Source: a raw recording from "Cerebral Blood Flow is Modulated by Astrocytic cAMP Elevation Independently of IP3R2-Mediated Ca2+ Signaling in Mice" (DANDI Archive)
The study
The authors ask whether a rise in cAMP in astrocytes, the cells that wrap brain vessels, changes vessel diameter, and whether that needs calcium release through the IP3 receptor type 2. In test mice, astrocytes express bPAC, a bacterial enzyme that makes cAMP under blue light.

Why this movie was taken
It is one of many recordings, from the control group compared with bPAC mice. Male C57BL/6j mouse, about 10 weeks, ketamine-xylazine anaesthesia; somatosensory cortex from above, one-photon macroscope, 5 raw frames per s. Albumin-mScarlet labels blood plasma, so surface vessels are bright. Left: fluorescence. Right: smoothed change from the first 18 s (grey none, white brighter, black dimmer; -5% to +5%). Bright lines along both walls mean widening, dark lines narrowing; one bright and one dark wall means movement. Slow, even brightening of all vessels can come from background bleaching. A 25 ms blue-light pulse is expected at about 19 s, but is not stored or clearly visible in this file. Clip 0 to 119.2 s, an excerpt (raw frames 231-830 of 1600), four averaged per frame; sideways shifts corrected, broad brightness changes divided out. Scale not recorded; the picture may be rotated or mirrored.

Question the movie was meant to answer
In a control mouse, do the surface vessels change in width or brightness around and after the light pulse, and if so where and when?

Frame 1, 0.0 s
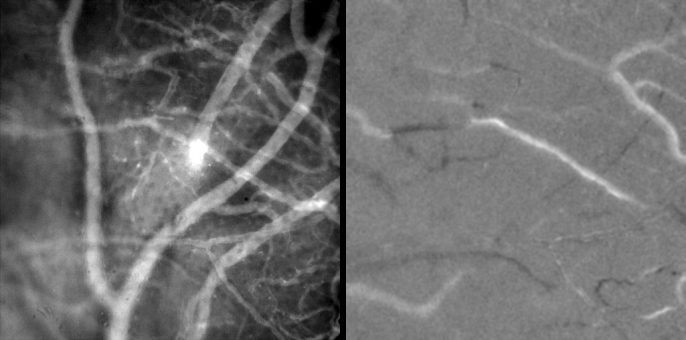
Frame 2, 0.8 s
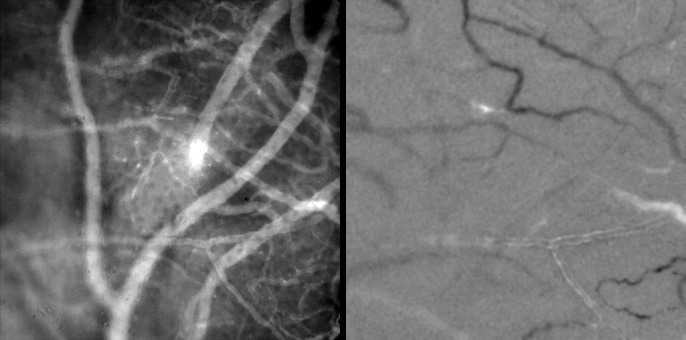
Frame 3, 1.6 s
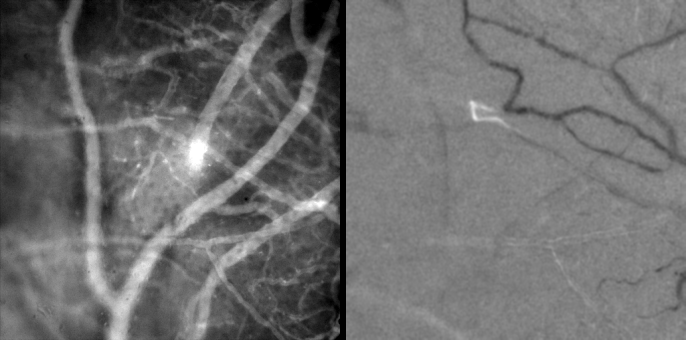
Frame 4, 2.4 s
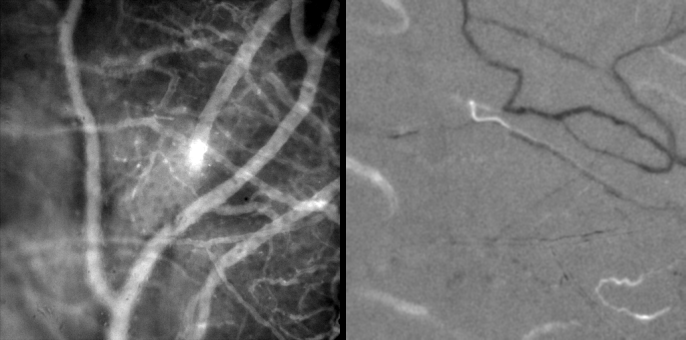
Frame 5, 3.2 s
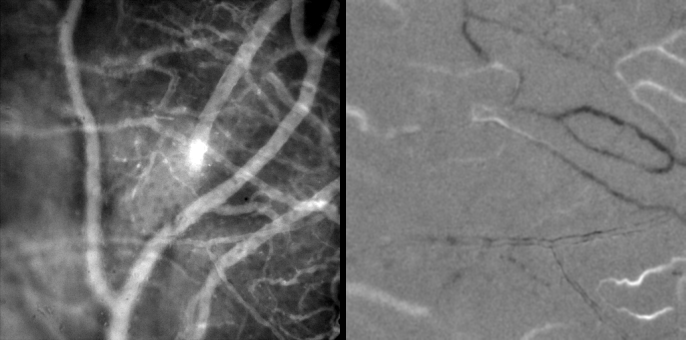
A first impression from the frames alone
Shared cycle of about 3 to 4 s: arteriole walls swing roughly opposite to the plasma content of small venules. Seen: paired arteriole wall lines are bright at 0.8, 24.0, 43.2 and 61.6 s and dark at 3.2, 64.0, 84.8 and 88.0 s. Several venules or their feeders are plasma-rich when the arteriole is dark (64.0, 84.8 s) and dark when it is bright (24.0, 43.2, 61.6 s). Established: red cells exclude labelled plasma, and red-cell share at branches depends on flow. Inference: a small oscillation in arteriolar width or pressure may modulate red-cell delivery to the capillary bed, so that venular composition reports arteriolar tone. The cycle is faster than the roughly 0.1 Hz usually given for cerebral vasomotion. Undersampled heartbeat or breathing is not excluded.

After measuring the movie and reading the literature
Small brain veins pulse in step with arteriole
In one recording of an anaesthetised mouse, a small brain artery narrowed and widened about every three to five seconds, and the small veins around it carried brightness waves along their length in the same rhythm; similar vein waves, but no pulsing artery to compare them with, were seen in three of five other recordings.

Two needed tests come first. Aliasing cannot be excluded without raw fast frames and heart and breathing records, which are not available. And the test of the boldest reading, that venules receive blood opposite to arteriole width, did not clearly support it.

What is seen. In 1 of 6 movies an arteriole branch narrows and widens every three to five seconds. Fitted width varies by 2.4-3.7% and lumen brightness by about 5%, together, in 2 of 3 segments (the third fit failed), while 2 of 2 large veins change by 0.2-0.3%. The rhythm fills 0.2-0.36 Hz and precedes the expected light pulse. All 13 small-vessel regions are time-locked to it, one marginally; mean pixel coherence is 0.68 against at most 0.44 in 126 shifted comparisons.

The reader's 'opposite' is too simple. 65% of the venule signal lies in the opposite half-cycle, but all phases occur, changing along each vessel. By eye, 12 of 13 vessel ends were near opposite. An automatic skeleton gave 7 of 18, 10 of 18 and 11 of 15 upstream-type ends at three thresholds, with downstream-type ends similar at two. I do not keep it as a result.

Could excerpting or averaging have made this? Frames are four 5 Hz images averaged, so a heartbeat or breath could fold to this frequency. Carried patterns should share one delay at all frequencies; folding breaks that. The unaliased delay fits best in 11 of 12 paths, one tied, clearly in a loop in mouse 987 (-36, -32, -27 ms per pixel) and moderately in the long and zigzag venules here; elsewhere margins are small, and the fast band is not independent. I put folding at about 15%. Dividing out broad brightness does not make it: 5 of 6 spots survive local subtraction. Display smoothing cannot create travel along vessels (inference).

Venule waves at 0.25-0.30 Hz recur in 3 of 5 other movies, three other animals, one expressing bPAC; they are absent in a second field of this mouse and in one further mouse. No arteriole could be paired there.

Untested: cause and mechanism. Red-cell share is the natural reading of brightness, but oxygenation at 560 nm would look alike; arteriole and venules may both follow pressure or breathing.

The source paper could not be read; the record is silent. The nearest opened paper reports flow oscillations in this band in rat pial arterioles and venules and attributes them to respiration (PMC5622169). What is left as new is one mouse field where venule brightness waves are locked to an arteriole's width and move along single venules: a new case of a known kind.

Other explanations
1. Undersampled heartbeat or breathing: about 15%. For: 5 Hz raw frames averaged by four; no ECG or breathing record. Against: unaliased delay preferred in 11 of 12 paths (decisively only in a few); similar peak frequency in 4 of 5 animals.
2. Systemic pressure rhythm or truly slow breathing moving artery and veins together: about 40% as the ORIGIN; compatible with transport in veins. For: field-wide locking; ear arterioles of conscious mice show 0.25 per s vasomotion abolished by hexamethonium, infrequent under anaesthesia (PMC4188025); the 0.15-0.5 Hz band in rat pial vessels is attributed to respiration (PMC5622169). Not testable here.
3. Venule brightness reports haemoglobin oxygenation: about 25%. Excitation is listed as 560 nm, where haemoglobin absorbs (established knowledge). Needs two wavelengths or labelled red cells.
4. Movement, defocus, flicker, display scaling: under 3%. Large veins barely change; opposite phases coexist.
5. Self-generated red-cell fluctuations at bifurcations without an arteriole: under 10% in the main movie because of locking to the arteriole; untested in the other three.

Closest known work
NEAREST OPENED: PMC5622169 (passages): rat pial arterioles and venules both show laser-speckle flow oscillations at 0.15-0.5 Hz, the dominant band in venules, attributed to respiration and sampled at 1 Hz. Same: band, both vessel types. Left as new: time-locking of venule brightness to an arteriole's width in one mouse field, and phase moving along individual venules.
PMC12715225 (passages): rat vasomotion near 0.1 Hz, arterial, travelling at 11.2 mm/s in the example, deoxyhaemoglobin aligned with draining veins. Differs: species, frequency, method.
PMC11023696 (passages): mouse cortex vasomotion near 0.1 Hz, entrained at 0.25 Hz by visual stimuli; awake, blood volume.
PMC4188025 (passages): mouse ear arterioles at 0.25 per s; different bed.
PMC6750893 (passages): red-cell partitioning makes capillary flow fluctuate; no arteriole-driven rhythm in the passages read.
PMC12159494 (search abstract only): travelling haemodynamic waves in rat neuroinflammation.
PMC11257831 (Broggini et al. 2024, 'Long-wavelength traveling waves of vasomotion modulate the perfusion of cortex', known from a reference list): could not be opened and may hold relevant downstream data.

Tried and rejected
Fixed opposite phase of all venules: rejected. Opposite phase at upstream ends: 12 of 13 by eye, not clearly upheld automatically, 7/18, 10/18, 11/15; no longer claimed. Aliasing: less well supported than the unaliased reading, 11 of 12 paths with 1 tie, many narrow margins. Earlier paths that left the vessel or were ambiguous (988 m with 31 ms/px mid-band and 0.6 low-band; 987 v1, v3) had low stacking scores and were left out of the 12; 988 m disagreed with a single delay. Light response: rejected. Movement or defocus: rejected for the branch. Dividing out broad brightness: 5 of 6 spots keep phase and coherence after local subtraction, 1 unstable. Faint antiphase in tissue and large veins (about 0.1%) not interpreted; it may come from the division. Median frequencies in checks are pulled by the band-pass; repeats rest on unfiltered spectra.

